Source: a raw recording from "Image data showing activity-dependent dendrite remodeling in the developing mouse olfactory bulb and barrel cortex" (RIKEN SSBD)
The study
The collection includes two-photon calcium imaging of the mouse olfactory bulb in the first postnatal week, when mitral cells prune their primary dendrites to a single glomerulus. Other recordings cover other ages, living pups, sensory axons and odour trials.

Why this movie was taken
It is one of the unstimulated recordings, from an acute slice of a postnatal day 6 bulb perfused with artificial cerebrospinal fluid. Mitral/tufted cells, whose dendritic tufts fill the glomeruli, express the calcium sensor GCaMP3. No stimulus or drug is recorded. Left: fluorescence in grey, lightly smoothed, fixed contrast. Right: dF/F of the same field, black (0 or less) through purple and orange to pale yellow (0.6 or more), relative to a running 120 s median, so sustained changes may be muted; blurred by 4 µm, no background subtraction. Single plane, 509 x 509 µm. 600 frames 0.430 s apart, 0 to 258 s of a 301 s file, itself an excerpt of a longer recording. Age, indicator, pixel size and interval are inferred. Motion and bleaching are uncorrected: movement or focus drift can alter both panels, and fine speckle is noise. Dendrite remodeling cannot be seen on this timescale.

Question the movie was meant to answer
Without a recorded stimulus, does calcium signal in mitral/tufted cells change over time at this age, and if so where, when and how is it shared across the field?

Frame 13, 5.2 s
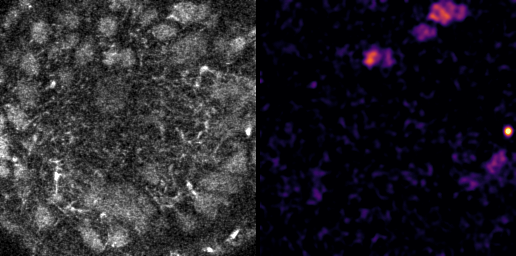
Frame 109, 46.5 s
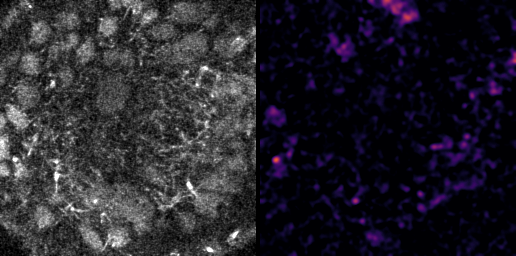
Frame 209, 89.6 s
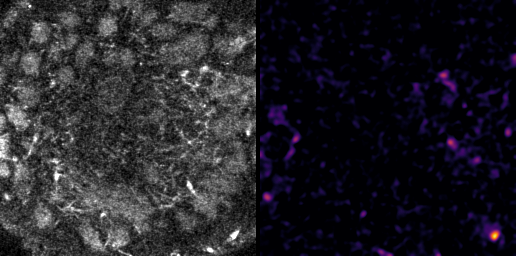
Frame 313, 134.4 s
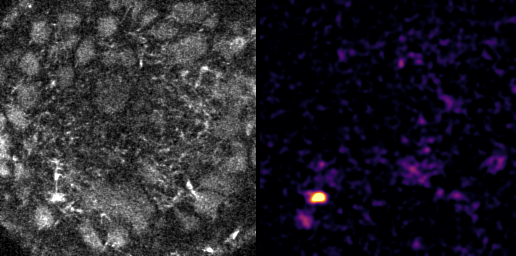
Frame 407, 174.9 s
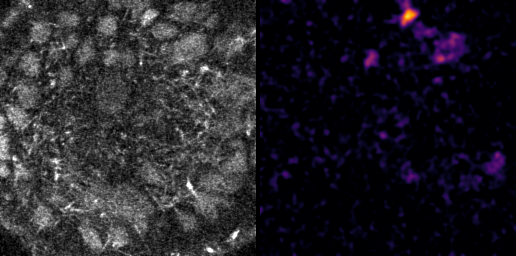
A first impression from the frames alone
Two touching tufts fire with different partners: one with the top tufts, the other with the dim-centre patch. Seen: the left tuft is active without the right one at 7.3, 51.3, 95.6 and 174.9 s. The right tuft is active without the left at 218.8 and 257.6 s. They overlap at 5.2 s with unequal strength. In the sampled frames the left tuft is on with top tufts at 51.3, 95.6 and 174.9 s. The right tuft fires with the dim-centre patch at 218.8 s and again around 256.7 to 257.6 s. The notes conclude that distance sets coupling, with the highest correlation under 40 µm, yet this very close pair mostly separates. Inference: local spread by glutamate cannot be the only rule. Glomerular identity, a glial or juxtaglomerular barrier, or shared interneuron partners may assign each tuft to a separate group. Cells that still send dendrites to both the right tuft and the dim-centre glomerulus could also link them at P6.

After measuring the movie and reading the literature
Touching glomeruli are weakly coupled, not split
In one slice of newborn mouse olfactory bulb, two small glomeruli that nearly touch often light up separately and lean weakly towards different neighbours, but they share more events than chance would give when small events are counted, and the claimed split into a 'top' group and a 'dim-centre' group fails over the whole recording.

The tests that would establish the mechanism (tracing dendrites between these glomeruli, blocking glutamate or inhibition) cannot be run here, and the main statistical tests of the two-group claim came out against it.

In the first postnatal week mitral and tufted cells of the mouse olfactory bulb generate their own activity. The first reader proposed that two nearly touching tufts belong to different groups: the left with tufts at the top, the right with a dim glomerulus beneath.

What is seen: the tufts are separate bodies and the field is steady. All seven quoted frames show the stated left/right balance, though at 257.6 s the dim glomerulus is almost dark, having peaked about a second earlier.

Over 600 frames they are weakly positively correlated (r=0.18, p=.007 alone, not significant after correction over 465 pairs; 0.15 after local background subtraction). How often they fire together depends on where an event is drawn: 5 of 12 right-tuft events at a strict threshold (3.2 expected, p=.16), 20 of 32 at the lowest (11.1 expected, p<.002). 'Mostly separate' thus holds for large events only. The pair is looser than most at its distance, yet 3 of the other 12 clean pairs under 55 um are looser still.

Partners: the right tuft does covary with the dim glomerulus (r=0.19), the left does not (0.06), but the difference is p=.057, and after background subtraction the link is 0.14 and loses corrected significance. The top tufts as a group favour neither (p=.45); top tuft 3 goes with the right tuft. The left tuft's clearest partner is its other flank neighbour (r=0.26; 25 of 43 events, 14.5 expected).

Across the field mean correlation falls from 0.29 (9 pairs under 50 um) to zero beyond 120 um, also after background subtraction. The simplest reading is mostly independent glomeruli with weak, uneven coupling to near neighbours. The nearest paper I opened, a review (PMC11873734), describes such a glomerulus-specific patchwork from P3, preceded by waves at P1-2; the P2 movie is broadly synchronous.

Could the data handling produce it? The single plane, blur and scatter can add apparent coupling between neighbours and from passing dendrites; the running baseline hides sustained change; the excerpt gives few right-tuft events. Sampling still frames produced most of the apparent split: shared events at 30, 141 and 226 s were not among them. Barriers, shared interneurons and cells reaching both glomeruli are untested. The claim covers one trio in one slice.

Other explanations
1. Two discrete assemblies (L with top, R with P). For: R-P .19 vs L-P .06. Against: top-group difference p=.45; top tuft 3 goes with R; R shares more small events with L (20/32) than with P (16/32); L-R stays .17 after removing P and the mean of other ROIs; R-P contrast p=.057 and chosen after viewing. About 0.04.
2. Cells with dendrites still in both R and P. For: dendrite pruning is near but not at completion at P6 (PMC10644373 passage). Against: P brightens faintly and diffusely during R events and not in proportion (R 2.06 with P .22; R .52 with P .78). Decisive test, dye fills, cannot be run. About 0.1 as a contributor.
3. R's own dendrites over or under P, or scattered light. For: R seed map includes processes between them; R-P drops to .14 and loses corrected significance after ring subtraction. Against: it does not vanish, and P does not scale with R. About 0.3 as a contributor.
4. Selection of still frames. The quoted windows are real, but shared events at 30.1 s (R 1.43, L .89), 141.5 s and 225.8 s were not sampled. Explains most of the claimed dichotomy; about 0.75.
5. Motion, focus or repeated frames: drift 0.1 px or less, consecutive frames carry different noise, global trace sd 1.4%. Unlikely.

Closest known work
PMC11873734 (opened; nearest): same tissue, ages and activity, glomerulus-specific patchwork from P3 and synchrony earlier. Differs: no pairwise coupling against distance in the passages read; what is left as new is only weak, uneven neighbour coupling in one slice. PMC6325062 (opened in passages): mitral cells contact neighbouring glomeruli at P1 and then select the nearest; anatomy only. PMC10644373 (opened in passages): most mitral cells have one primary dendrite by P6; anatomy only. PMC13116878 (opened in passages): stable glomerulus-specific basal activity in adult awake mice. PMC6709216 (abstract only): extrasynaptic excitation within glomeruli.

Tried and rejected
Not supported: L in a top group (p=.45); R-P resting on the quoted events (r .19 to .20 without them); lead-lag order (L-R, R-P, L-5 and R-3 all peak within one frame of zero); frame repeats and drift. My first event count (5/12) used a strict threshold that missed small R events such as 5.2 s; lower thresholds move the result towards shared firing. Positive controls: the same measure gives .89 for two parts of what is probably one structure (28, 29), .77 for ROIs 8 and 20, and broad synchrony at P2. Shift p-values have a floor of .0018. Not possible: dye fills, pharmacology, other slices, other focal planes.

